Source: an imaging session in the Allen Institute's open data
# Inhibitory cells that peak on the second look: somatostatin neurons in mouse visual cortex

Many neurons in visual cortex respond most when a picture first appears and less when it repeats. In this mouse, several inhibitory neurons did the reverse. When their favourite picture replaced another, four of eight somatostatin cells gave nearly twice as large a calcium response to its second flash as to its first. The mouse had to report the change on the first flash, so their full response came after the moment that mattered.

The other cells show how varied one genetic class can be within a single microscope field. One responded fully at once and followed the animal's movements. Two were most active in the blank gaps after certain pictures. Another was busy in front of an empty screen before the task and almost silent in front of the same screen afterwards.

## The cells and the experiment

Somatostatin (Sst) cells are one of the main classes of cortical inhibitory neuron. Other work has shown that those in the upper layers collect excitation from surrounding pyramidal cells and return inhibition, largely to their dendrites. They are themselves inhibited by VIP interneurons. Their excitatory inputs are unusual in starting weak and strengthening with repeated use, a property called facilitation (Stachniak et al., 2023, Journal of Neuroscience).

The eight cells, called A to H here, lay 275 micrometres deep in the primary visual cortex of a five-month-old male mouse in the Allen Institute's Visual Behavior project. Their activity was followed with the calcium indicator GCaMP6f. Signal sizes are percentages of resting fluorescence, after removing the glow of the surrounding tissue. They are best compared within a cell, and they are not spike counts.

For an hour, a natural image flashed for 250 ms every 750 ms. Now and then it changed to another of eight images, and a prompt lick earned water. There were 241 changes, five of them rewarded automatically, and 182 skipped flashes. Five minutes of grey screen came before and after, and a 30-second film then played ten times. The images were not those the mouse had trained on, but it had seen them in four earlier sessions.

The mouse worked for 26 minutes, licking in a steady rhythm. It caught 25 of 44 changes, but the rhythm alone would have caught about half, so it may have been relying on timing. Then it largely stopped and caught only 9 of the remaining 192. Most of the changes described below therefore went unanswered.

## Each cell favours a few images

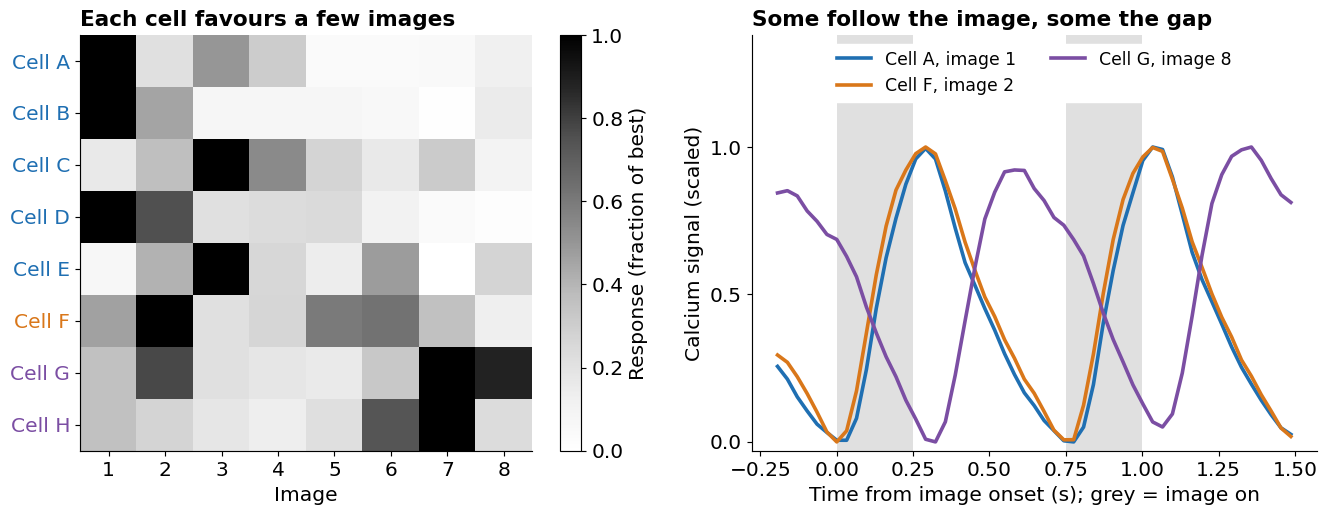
All eight cells distinguished among the images (left panel). In each, only one to three images evoked at least half of the best response. Cell B was the sharpest, responding 13 times more to its best image than to its median one. Preferences held across the hour, with correlations of 0.79 to 0.99 between early and late tuning.

Six cells, A to F, were excited by the flash itself. Their signals reached half height 120 to 200 ms after the image appeared and peaked at about 300 ms. Their favourites overlapped: three preferred one image, two a second, and one a third. Cells G and H preferred a fourth image, which drove the others weakly, and they peaked later (the right panel shows G with its second-best image).

Together the eight cells identified the image on 58% of single held-out flashes, against 12.5% by chance, helped by signal lingering from earlier repeats. They did this equally well while the mouse worked and after it had stopped. The inhibition these cells supply should therefore depend strongly on what is in the picture. Probably each cell samples pyramidal cells covering a particular part of the scene, so a favourite image may simply have strong contrast in the right place.

## The second flash beats the first

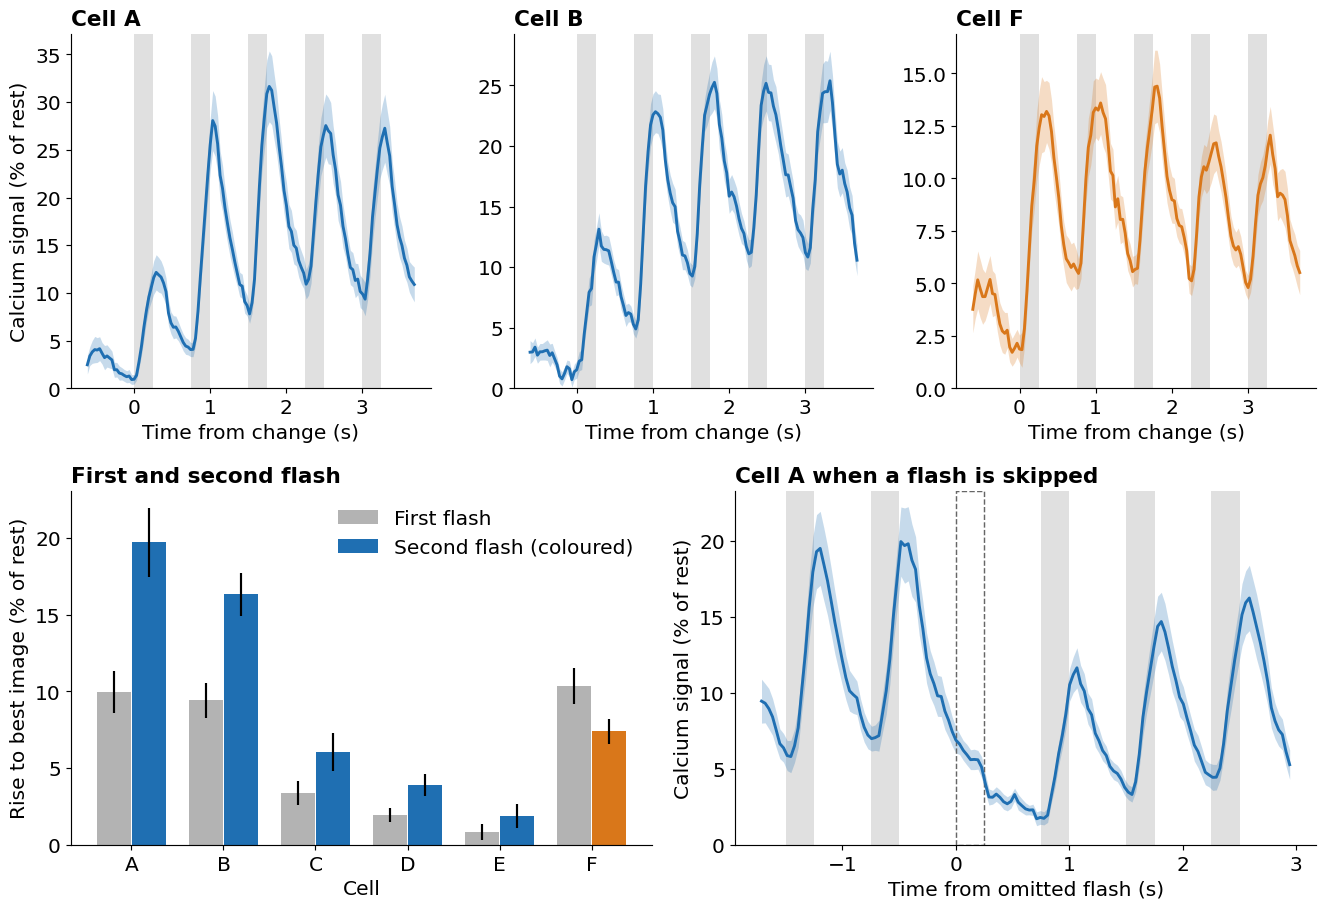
The upper panels show three cells as their best image takes over from another. Grey bars mark flashes, and shading and error bars give standard errors. Cell A rose by 9.9% on the first flash and by 19.7% on the second, each measured from the level just before that flash. Cell B rose by 9.4% and then 16.3%. The second response was the larger on 27 of 31 occasions in A and 28 of 31 in B.

The ratio of second to first response was 2.0 in A (95% interval 1.6 to 2.6), 1.7 in B (1.5 to 2.0), 1.8 in C (1.1 to 3.0) and 2.0 in D (1.4 to 3.2). Cell E leaned the same way, but its small responses showed the effect reliably only when all images were pooled.

Cell F was the exception. It responded fully to the first flash, and its second rise was 0.71 of the first. Allowing for the fading signal beneath the second rise brings that to 0.87, so F is either steady or mildly depressing. It was also the most broadly tuned of the six.

A change can provoke licking and running, but these did not cause the growth. With the mouse motionless and not licking, the ratios were still 2.0 in A and 1.8 in B. They were similar early and late in the session. The surrounding tissue grew by at most a third, and leaving its glow in or subtracting extra barely altered the ratios in A and B.

The indicator itself is a harder rival to dismiss, because GCaMP6f can brighten disproportionately when calcium is already raised. Responses did tend to be larger when more signal remained from the preceding flash. Crediting all of that to the indicator leaves ratios of 1.3 to 1.6, reliable only in A. Firing may therefore grow by less than the signal does.

The known facilitation of synapses onto Sst cells is one explanation, although that is usually measured with pulses tens of milliseconds apart and here the memory bridged half a second of blank screen. Alternatively, a change may briefly excite VIP cells, which hold the Sst cells down for one flash. Unfamiliar sets of images do drive VIP cells in this task (Garrett et al., 2020, eLife), but none were recorded here. Opposite forms of adaptation within the Sst class also have a precedent. During ten seconds of continuous stimulation, 32% of Sst cells grew more responsive and 68% less so (Heintz et al., 2022, Nature Communications).

The extra activity may make the images slightly easier to tell apart. The fresh rise in the six flash-driven cells identified the image about equally on the first and second flashes, 42% and 45% of the time. Allowing for the fading signal beneath each rise, the figures were 40% and 50%.

## The boost fades with a pause, and with further repetition

When a flash was skipped, no cell responded strongly to its absence. Cells A, B and F simply decayed towards rest. Cells D and E rose by about half a percent at most.

The pause did affect the next flash. If the boost were a short-lived trace of recent input, lengthening the blank from 0.5 to 1.25 seconds should erode it. Ordinary fatigue predicts the opposite, a larger response after a rest. Cell A came back weaker and then rebuilt (lower right panel above). After allowing for the fading signal, the response to favoured images following a skipped flash was 0.7 to 0.8 of normal in A, B, C and E, and about 0.4 in the weakly responding D. Cell F, which had no boost to lose, stayed at 1.0. Without that allowance, A and D were still reduced, but B was unchanged.

This fits a trace lasting about a second, but it does not single out facilitation. A pause also lets calcium fall, and VIP cells ramp up during skipped flashes when images are familiar (Garrett et al., 2020).

The boost also waned when the flashes kept coming. Cells A to D responded most on the second or third flash. By flashes six to ten, responses had fallen to about 0.7 to 0.8 of that level in A, B and C, to 0.5 in D and to 0.84 in F. The fall persisted with the mouse still, and E showed no reliable decline. Responses then levelled off, and flashes 21 to 30 were not reliably weaker than flashes six to ten. In the few sequences that ran longer, up to two minutes, A to D tended to weaken further.

One simple account is that a fast boost rides on excitatory input that adapts over a few seconds. These cells were most strongly recruited by an image that had just begun to repeat.

## Responses rise and fall with the mouse's rhythm

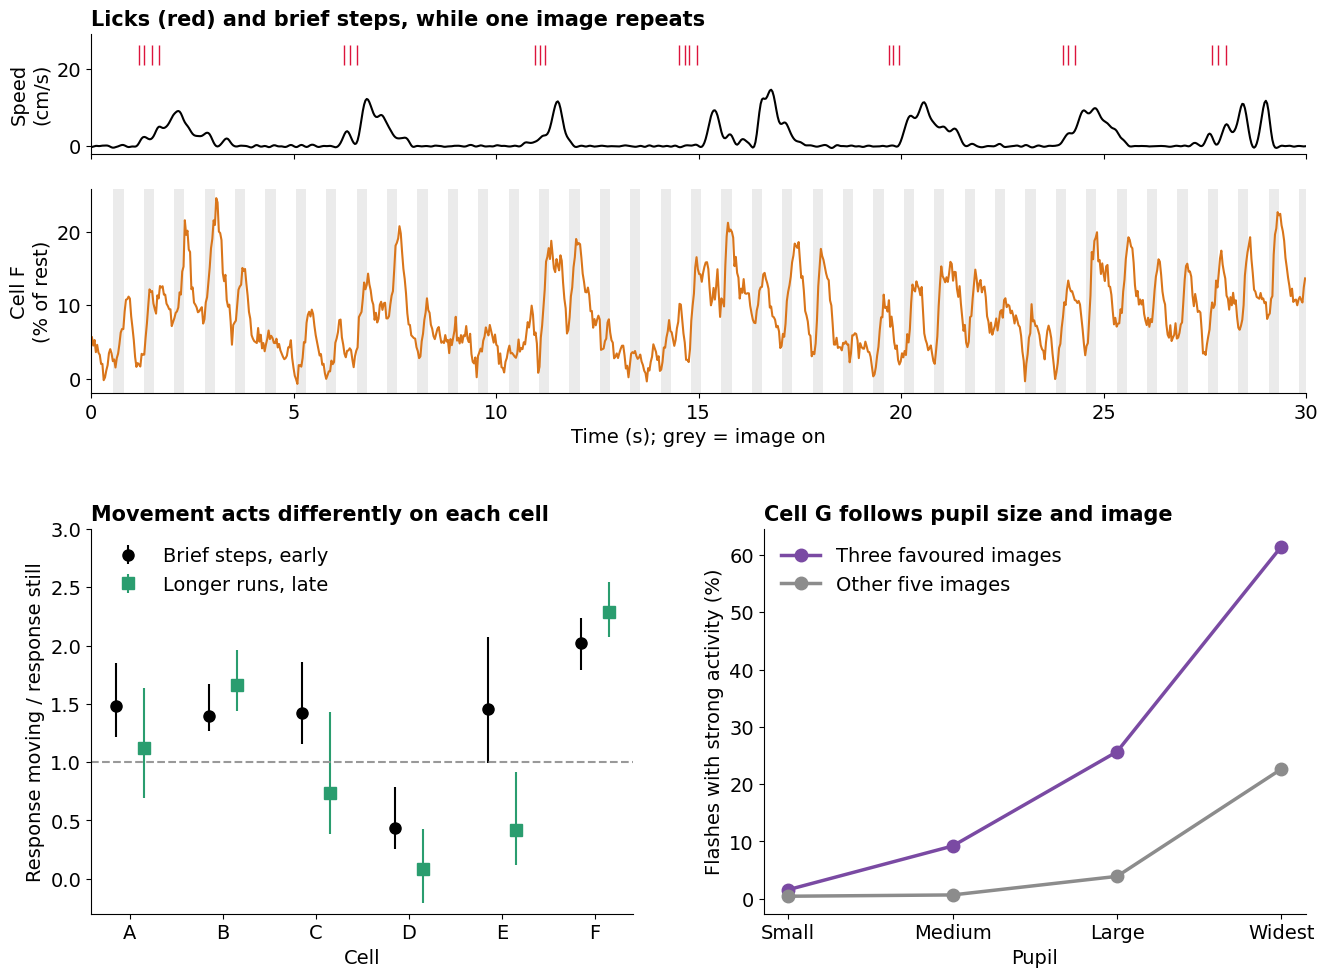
While it worked, the mouse made 334 bouts of licking, typically 4.5 seconds apart. It followed 93% of them with a brief movement on the running disc and then stood still. Its pupil widened and narrowed on the same cycle.

Some Sst cells followed this cycle, so identical flashes evoked alternately large and small responses (upper traces). Cell F rose by about 7% to a favoured image at the start of a licking bout and by about half that three seconds later. During the brief steps, responses were 2.0 times their stationary size in F and 1.4 to 1.5 times in A, B and C (lower left, with 95% intervals). These effects remained after allowing for gaze direction and for sideways movement of the brain under the microscope.

Later the mouse sat for long periods, broken by longer runs with a widely dilated pupil. Responses then grew 2.3-fold in F and 1.7-fold in B. Cells A and C showed no clear change, and D and E were suppressed. Cell E fell to 0.4 of its stationary response. Cell D fell to between 0.1 and 0.6, depending on how much surrounding glow is removed from this faint cell.

The eyes also shifted during these runs, moving the picture across the retina. Gaze could account for most of E's suppression and about half of B's enhancement. It did not account for D's suppression or for most of F's enhancement.

Commitment to the task had no consistent effect of its own. With the mouse still, A responded about a third less in the working period and F about a fifth more, but both differences were marginal and could reflect elapsed time. Responses to changes did not differ detectably between hits and misses.

Other studies have found that locomotion generally increases Sst responses during visual stimulation (Pakan et al., 2016, eLife; Dipoppa et al., 2018, Neuron), and that Sst subtypes differ in their preferred behavioural state (Bugeon et al., 2022, Nature). A cell-by-cell balance between extra excitation and extra VIP inhibition could produce the mixture seen here.

## Two cells are active in the gaps

Cells G and H were quiet for most of the task and then became very active for seconds at a time. Their signals exceeded 15% on only 7% and 5% of flashes.

During its active spells, cell G ran opposite to its neighbours. For two of its three favoured images, its signal fell throughout the flash and turned upward about 70 ms after the image vanished. It peaked 0.6 to 0.7 seconds after image onset, when the other cells were nearing their lowest point. For its best image, however, it turned upward at about 150 ms, while the picture was still on the screen.

During the task, G's activity went closely with arousal (lower right panel above). With a small pupil, its favoured images produced strong activity on 2% of flashes. With the widest pupils, more than about a quarter above the median diameter, they did so on 61%. The other five images reached 23% in that state. Pupil size alone predicted 24% of G's variation in held-out data, and adding the image raised this to 28%.

Continuous stimulation appeared to suppress G. When the mouse ran in front of the final grey screen, its signal averaged 10.6%. When the mouse ran during the film a few minutes later, with an equally wide pupil, it averaged 1.2%. That comparison rests on only a few runs. One guess is that G receives an arousal-related drive, is inhibited while a pattern is on the screen, and rebounds when certain patterns disappear. Excitation from cells that respond to image offset would fit too, but neither explains the early rise to its best image.

Cell H, whose outline overlapped B's but whose activity was distinct, also rose after its best image ended. It had no clear relation to pupil size. Two images accounted for 92% of its strongly active flashes. Why it ignored many appearances of those images is unexplained. If these two cells inhibit their targets in the usual way, some Sst inhibition arrives between images, just as the rest is withdrawing.

## A blank screen reveals a different set of cells

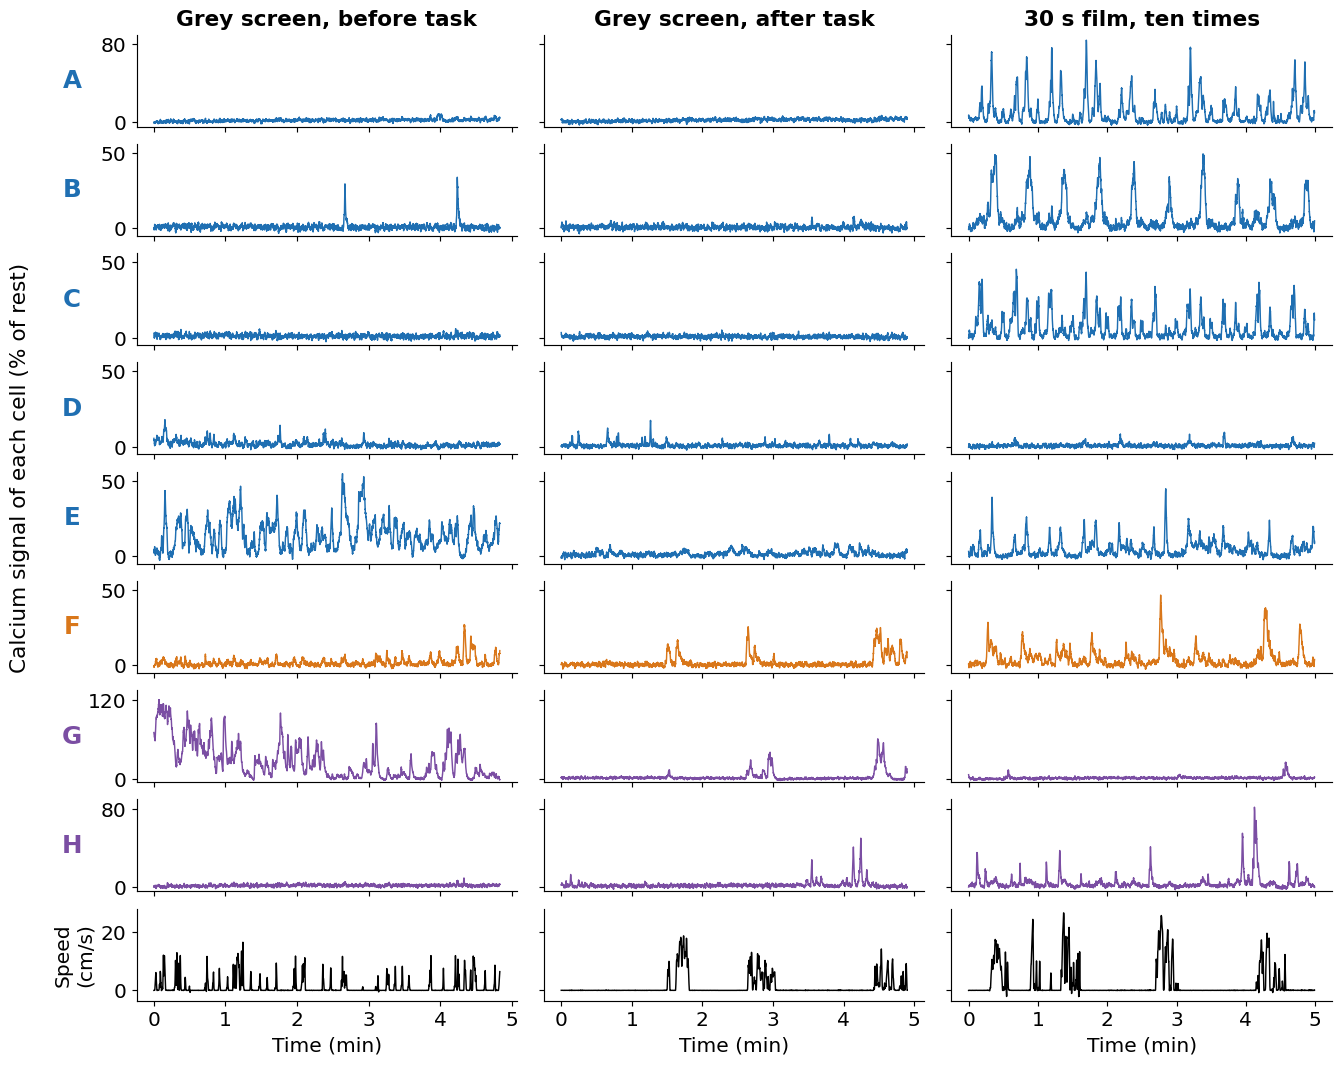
Three of the cells that grew with repetition did almost nothing without a stimulus. In ten minutes of grey screen, A and C never exceeded a 10% signal. Cell B did so twice, both times during apparent blinks, which could themselves have been visual events. Cell F was active when the mouse moved, correlating with running speed at about 0.5 in both grey periods. Its movement signal therefore needs no image.

Cells E and G behaved very differently in the two grey periods. Before the task they were above 10% for 58% and 63% of the time. Afterwards the figures were 0% and 8%. For both cells, the opening blank screen produced more sustained activity than the task did on average.

The amount of movement was similar, occupying 23% of the first period and 17% of the second. The pupil was larger afterwards, which should have favoured G. Cell E was still visible and responsive, because it gave clear responses to the film minutes later, although some drift in focus cannot be excluded.

One difference is that the mouse licked in 36 bouts before the task and never in the grey period afterwards. Thirst or expectation might sustain these cells. So might the recent handling and start of the experiment, since G's activity was already falling steeply in the first minutes. One session cannot separate these guesses.

On grey, correlations among the six flash-driven cells averaged 0.06 or less, but half of them were nearly silent.

## A film drives several cells reliably

The cells that were silent on grey were among the most dependable during the film. Single showings correlated with one another at 0.79 to 0.88 in A, B and C, and at 0.72 in F. Each had its own pattern of peaks, lasting from about one to several seconds.

In five of the six flash-driven cells, the best moment of the film exceeded the best image. Cell A reached 40% against 22%, and B reached 36% against 21%. Cell C, a modest responder throughout the task, reached 31% against 6%.

Longer activity lets calcium accumulate, and this could explain most of the film's advantage in A, B and F. Allowing for it, their best film moments roughly matched the second and third flashes of their best images. Cells C and E were still driven about three times harder by the film. They may prefer motion, or features that the eight pictures lacked.

## What this suggests about the circuit

In this one field, Sst cells were selective for images, and half of them reached their full response only when an image came back. If their firing follows their calcium, the dendrites they contact receive about half as much of their inhibition on the first flash of a favoured picture as on the second. That could help a change stand out from the repetitions just after it.

The idea agrees with work in auditory cortex, where silencing Sst cells released responses to repeated sounds but not to rare ones. In visual cortex, however, suppressing them reduced responses to unexpected stimuli, so their role is not settled (both reviewed by Ross and Hamm, 2020, Frontiers in Neural Circuits). Sst responses also grow over days as a stimulus becomes familiar (Hayden et al., 2021, Journal of Neuroscience). The growth seen here was much faster, and it recurred throughout the hour as each favoured image returned.

No pyramidal cells were recorded, and the doubling occurred in a mouse that was mostly ignoring the task. It is probably automatic, and its value for perception remains untested. Eight cells cannot establish subtypes or their proportions. They do show that an average Sst response would blend cells that differ in which flash they favour, when in the flash cycle they are active, and whether running helps or hinders them.

